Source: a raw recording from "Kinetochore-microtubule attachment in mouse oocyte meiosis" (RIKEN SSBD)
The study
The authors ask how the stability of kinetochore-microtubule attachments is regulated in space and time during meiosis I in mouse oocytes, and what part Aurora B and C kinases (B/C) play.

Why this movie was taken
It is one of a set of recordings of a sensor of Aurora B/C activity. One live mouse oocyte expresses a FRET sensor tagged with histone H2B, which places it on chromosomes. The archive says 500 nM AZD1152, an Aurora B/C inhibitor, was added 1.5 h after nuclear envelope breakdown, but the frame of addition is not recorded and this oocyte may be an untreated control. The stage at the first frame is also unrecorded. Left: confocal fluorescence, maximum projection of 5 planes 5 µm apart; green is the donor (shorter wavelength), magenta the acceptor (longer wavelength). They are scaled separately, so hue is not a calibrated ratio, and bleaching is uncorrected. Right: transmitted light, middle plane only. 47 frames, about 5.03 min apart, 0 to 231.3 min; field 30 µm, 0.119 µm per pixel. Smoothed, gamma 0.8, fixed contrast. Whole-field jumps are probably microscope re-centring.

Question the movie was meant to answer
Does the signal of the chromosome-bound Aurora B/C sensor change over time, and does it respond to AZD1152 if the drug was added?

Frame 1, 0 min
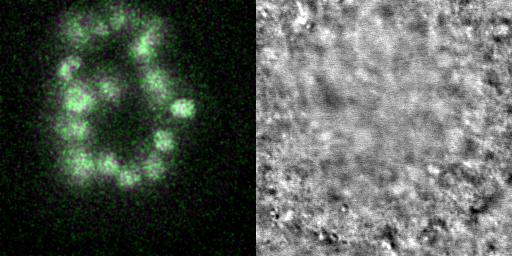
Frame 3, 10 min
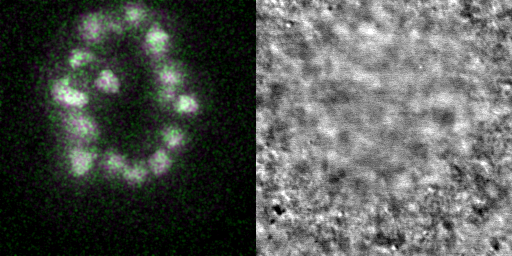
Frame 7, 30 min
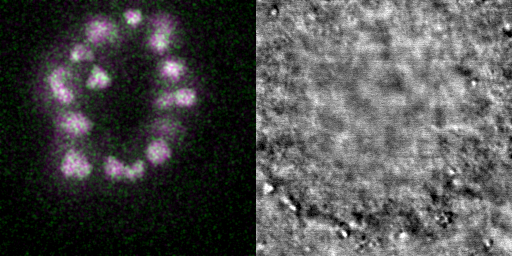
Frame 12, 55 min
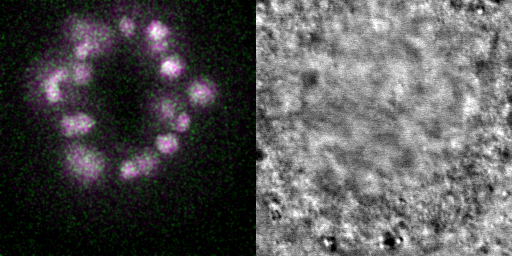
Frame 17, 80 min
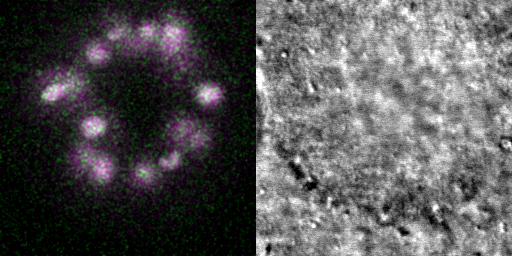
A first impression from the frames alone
Chromosome-wide sensor shift toward acceptor already in progress at the first frame, slow, and never reversed. Seen: every mass turns from donor-dominated to acceptor-rich between 0 and about 45 min, then the balance stays level to 231 min. My earlier notes describe donor falling while acceptor gains, with a time constant near 20 min. Established: in the usual H2B-linked Aurora B sensor, phosphorylation lowers FRET. Inference: net dephosphorylation, probably AZD1152 added at or before the first frame. The unusual parts are the missing baseline and the slow course, which could be set by drug entry, by phosphatase capacity on chromatin, or by acceptor maturation. Only the first two are about phosphorylation.

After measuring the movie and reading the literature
Inhibitor probably switches chromosome Aurora sensor off
In two of four mouse oocytes a chromosome-bound sensor of Aurora B/C kinase shifts towards high energy transfer over about 45 minutes and does not return, as an added Aurora inhibitor should make it do, although no record says which of the four oocytes received the drug.

Treatment comes first because it is the gap: no record says which oocyte received AZD1152, and no phosphorylation-dead sensor, washout or phosphatase block can be examined. What follows is a seen change and an inferred cause.

The change is real. In the main oocyte, L9, the chromosome-bound sensor goes from donor-rich to acceptor-rich in about 45 minutes, its displayed acceptor/donor ratio rising from 0.69 to 1.27, and then drifts only about 1 % per hour without returning. Of 15 chromatin masses at the first frame, 11 could be followed to frame 10, and all 11 rose 1.6- to 2.4-fold. Mean donor falls as mean acceptor rises, although summed acceptor in L9 hardly grows because the mask shrinks. Maximum projection and display gamma alter the size of the change, not its direction.

It occurs in 2 of 4 oocytes. L15 stays nearly flat for about 10 minutes and then makes the same change with a similar 16-minute constant. L2 and L19 show only small drifts. The first reader's 20-minute exponential is close, but a delayed or sigmoid curve fits better. Whether L9's shift had begun before filming is open: it already rises between frames 1 and 2.

Displayed ratios cannot be compared between movies. Rescaling by photon noise, which recovered known ratios in simulated movies within about 10 %, puts L2 near the starting level of the two responders and L19 near their final level. Rescaling by background light agrees for L2 and L15 but places L9's start higher and L19 in between. Two shared levels are therefore suggested, not established.

Phosphorylation lowers energy transfer in this sensor type (PMC4798973). The simplest reading is that L9 and L15 lost Aurora-dependent phosphorylation after inhibitor arrived near the first frame, about 85 % likely. L2 would be untreated; L19 already inhibited or carrying a non-phosphorylatable sensor. A drug-free decline in kinase activity is the main rival; only L2 argues against it, and its stage may differ. Acceptor maturation, a laser change and bleaching are disfavoured but not individually tested.

The speed does not reveal phosphatase capacity, since drug entry and phosphatase action give the same curve. A bistable switch, shown for Aurora B in HeLa cells in the nearest paper opened, is compatible and untested; uniformity between masses was measured by tracking in L9 only.

The source paper was not available, so Figure S6C was not seen; the file name and record suggest this is its intended readout. The finding is real but expected.

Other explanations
1. Drug-free fall of Aurora B/C activity on chromatin in prometaphase, about 9 %. For: it also raises FRET, and records are missing. Against: L2 stays level for 231 min, but its stage may differ and it is a single oocyte.
2. Acceptor maturation, about 2 %. Against: it would not by itself remove about 40 % of summed donor and then stop; L15 starts later; L2 stays level. For: no dead sensor was filmed here as far as is known.
3. Laser or detector change, about 2 %. Against: smooth over 9 frames, background nearly unchanged in L9 (donor 0.0196 to 0.0178, acceptor 0.0062 to 0.0057), and no matching shift in two other movies.
4. Donor bleaching, about 1 %. Against: mean acceptor rises while donor falls, then donor is stable. For: L9's summed acceptor hardly rises (1.02).
5. Focus, projection or mask artefact, about 1 %: per-mass ratios agree. L15 does have focus changes at frames 6-9, after its rise began.

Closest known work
Nearest opened: PMC4798973 (passages only; Aurora B bistability, eLife 2016). Same: H2B-targeted Aurora B FRET sensor, phosphorylation lowers FRET, inhibitor (ZM447439) gives low and high FRET states with single-cell time traces (its Fig. 5C, caption read). Differs: HeLa mitosis, another inhibitor, calibrated ratio. Left as new: only the time course in 2 mouse oocytes, probably already in the source paper.
PMC7363986 (opened, passages): cites Yoshida et al. 2015, apparently the source paper, for inhibitor at 3 h increasing correct attachments; no sensor data in passages read.
PMC11442388 (opened, passages): 0.5 uM AZD1152-HQPA on mouse metaphase II oocytes; no sensor found.
PMC5027284 (abstract only): Aurora A FRET biosensor, a different kinase.

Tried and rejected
Comparing displayed A/D between movies: rejected, because contrast is set per movie; simulated true ratios of 2-7 all display as 1.03-1.13.
Photon-noise rescaling: kept with caution (donor/acceptor scale 5.09, 5.38, 2.85, 5.66 for L9, L15, L2, L19; recovers known simulated ratios within about 10 %). It assumes shot-limited noise and keeps bleed-through.
Background-level rescaling: agrees for L2 and L15, disagrees for L9's start and for L19's level; background includes real haze, so it is judged weaker, but it counts against the two-level claim.
Linking masses: worked in L9 (11 of 15 to frame 10), failed in L15 and L19 (1 each; >=6 links: 3 of 4 up >1.3-fold in L15, 1 of 3 in L19) because of large movements. So per-mass uniformity is shown for L9 only.
Projection and display: a 5-plane maximum favours bright pixels but cannot drive two channels in opposite directions; gamma changes fold only, not direction. Summing over the mask is affected by its shrinkage.
Field jumps as a sign of drug addition: present in all movies, not specific. L19's near-empty frames dropped.

